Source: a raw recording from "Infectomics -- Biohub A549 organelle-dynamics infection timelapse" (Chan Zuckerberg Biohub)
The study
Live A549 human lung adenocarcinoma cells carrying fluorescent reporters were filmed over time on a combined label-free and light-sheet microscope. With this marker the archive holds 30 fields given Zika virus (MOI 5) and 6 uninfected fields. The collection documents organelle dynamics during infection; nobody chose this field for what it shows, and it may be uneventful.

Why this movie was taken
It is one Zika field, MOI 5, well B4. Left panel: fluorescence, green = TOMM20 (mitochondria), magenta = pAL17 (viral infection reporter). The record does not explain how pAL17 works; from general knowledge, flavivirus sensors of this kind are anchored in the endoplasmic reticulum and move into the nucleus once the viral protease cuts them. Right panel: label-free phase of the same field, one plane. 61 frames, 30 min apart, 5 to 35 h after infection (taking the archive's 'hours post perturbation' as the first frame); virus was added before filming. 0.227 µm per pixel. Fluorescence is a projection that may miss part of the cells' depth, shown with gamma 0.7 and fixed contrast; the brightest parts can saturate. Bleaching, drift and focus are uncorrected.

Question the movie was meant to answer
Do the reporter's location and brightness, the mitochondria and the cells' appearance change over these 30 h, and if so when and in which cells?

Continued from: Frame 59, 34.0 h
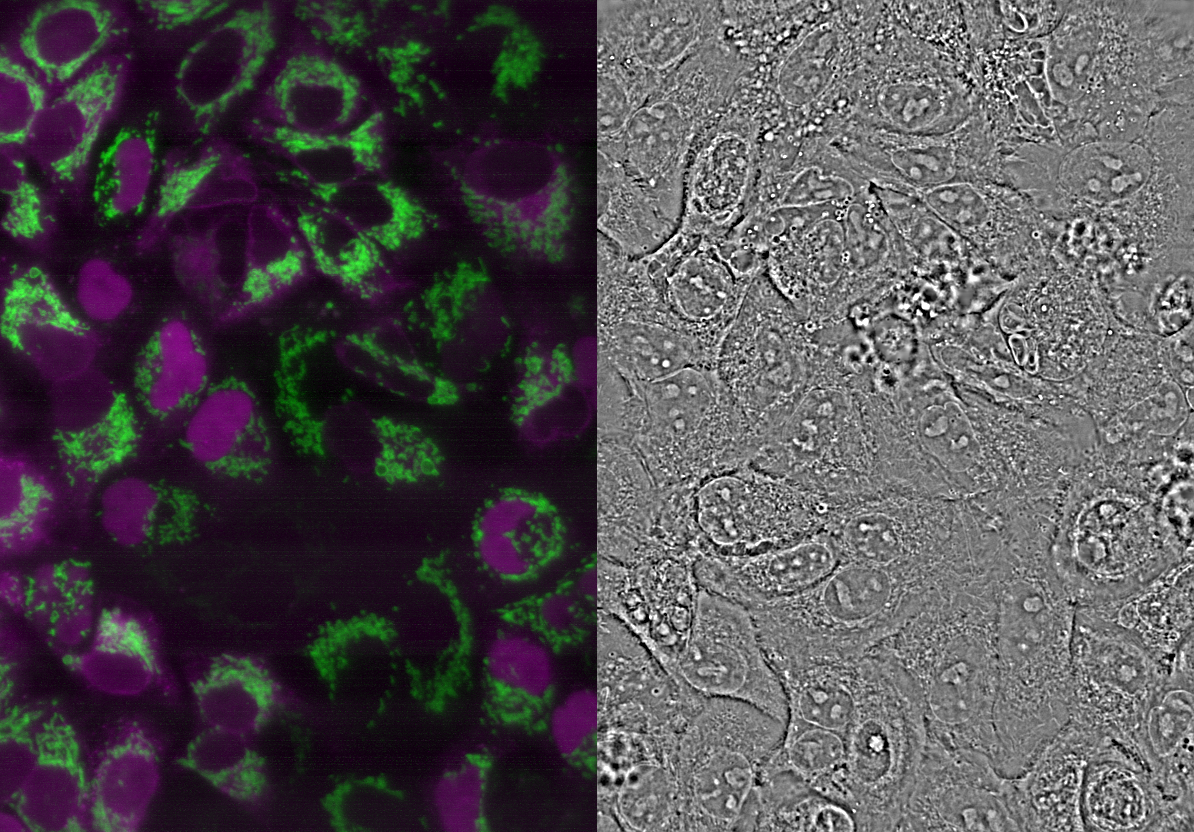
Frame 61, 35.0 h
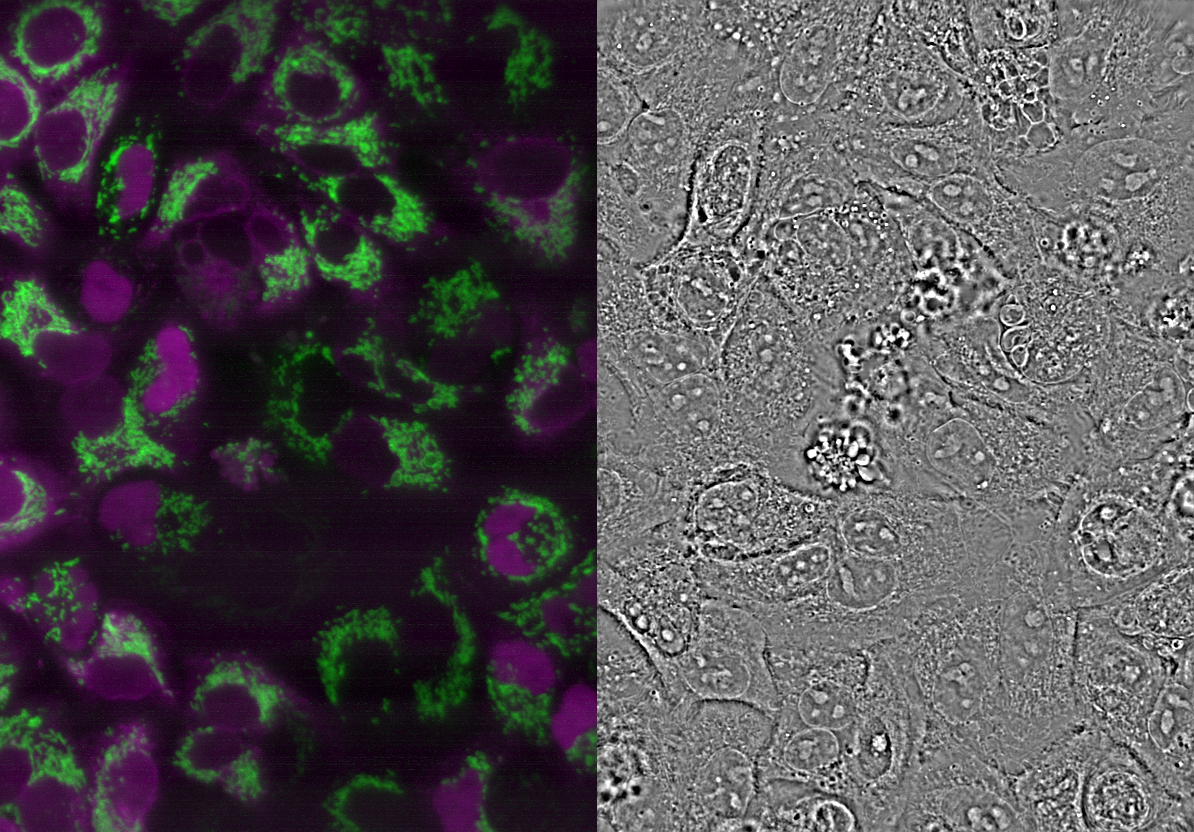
One of the likely infected cells dies abruptly. The lower of the two late-responding sisters left of center is still spread at 34.0 h, with a smooth nucleus full of pAL17 and capped by mitochondria. By 34.5 h it has collapsed into large refractile blebs, leaving a small compact pAL17 body and scattered mitochondrial fragments. By 35.0 h the mass is tighter, with weak, mixed signals. This suits apoptosis, probably with nuclear breakdown, though secondary lysis is possible. A neighbour's mitochondria then extend toward the gap.

Its sister survives with a kidney-shaped nucleus around mitochondria-rich cytoplasm. That nucleus was lobed soon after its birth and concave before this death, so neither the gap nor the sensor switch alone can have shaped it, and the shape is only weak support for infection.

In the upper cluster, pAL17 outlines a small dark round body beside the granular patch, perhaps a vacuole.

By 35 h roughly eight cells have nuclei clearly brighter than their cytoplasm. At least two cells with strong nuclear signal have died, but cells without it died too. Most mitochondria remain networked, so infection-specific remodelling is unproven.

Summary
Zika's NS2B-NS3 protease works at the ER, so a tethered sensor should enter the nucleus once cut. Many nuclei already held diffuse pAL17 at 5 h; dividing cells lost it and daughters regained it, and uninfected fields show the same haze, so this is a soluble baseline. A different, sustained change follows: two nuclei brighten from 10.5 to 12 h, then a binucleate cell right of center, the cell left of the upper cluster and one near the left edge roughly double by 20 h. Two sisters born at 20 h switch together, mostly between 26 and 31 h, their cytoplasmic signal falling, and two lower-right nuclei fill by 29 to 30 h. The upper cluster's nuclei stay dark and its cells divide around 20 h. Divisions run from 7 to 31 h, with mitochondria dispersing and rebuilding. Cells collapse into blebs, probably by apoptosis, from 12.5 h, some with bright nuclei (28.5, 34.5 h), some without.

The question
Largely answered for the reporter. It moves from cytoplasm to nucleus in a minority of cells, asynchronously, from about 10 h to 30 h. Smooth nuclei at least 1.8 times brighter than their surroundings went from 4-11 detections per frame before 15 h to 12-25 from 16 h, and rose similarly in another infected well, but mostly stayed at 2-7 and never passed 10 in the sampled frames of two uninfected fields, both from one well. That supports viral cleavage, though pAL17's design is undocumented and no viral antigen was stained. Fading puncta occur in controls too and are mostly bleaching or turnover. Death also looks infection-linked: strongly refractile area, including lingering debris, grew from 0.7 to 7.4% here and from 1.6 to 11.9% in the other infected field, against at most about 2.5% in controls, although individual deaths do not require a bright nucleus. Mitochondria change mainly with division and death; some likely infected cells have short pieces, but general remodelling is unproven.

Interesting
1. Nuclei did not brighten and then divide in the cells I followed, but division can come first: two sisters switched together six to eight hours after birth. Infection may be inherited and then arrest the cycle, or the sisters may share timing by chance. Low-to-moderate confidence, one traced pair. Track lineages with a FUCCI reporter, then stain NS3, with mock controls.

2. Some bright nuclei are hollowed on one side. Zika replication vesicles gather on one side of the nucleus in A549 cells (PMC13288479) and could push on it. Moderate confidence in the shape, low in its cause: the right-of-center example is two nuclei, one sister's nucleus was lobed before it switched, and bean-shaped nuclei also occur in uninfected fields. Image lamin, ER and double-stranded RNA together, and use a replication inhibitor.

3. Large clear vacuoles appear in a top cell at 23 h and as a honeycomb at upper right at 35 h; pAL17 outlines round bodies near the upper cluster at 35 h. They could be swollen ER, endosomes or taken-up debris. Low confidence. Test with ER, LAMP1 and viral markers, and compare with uninfected fields.

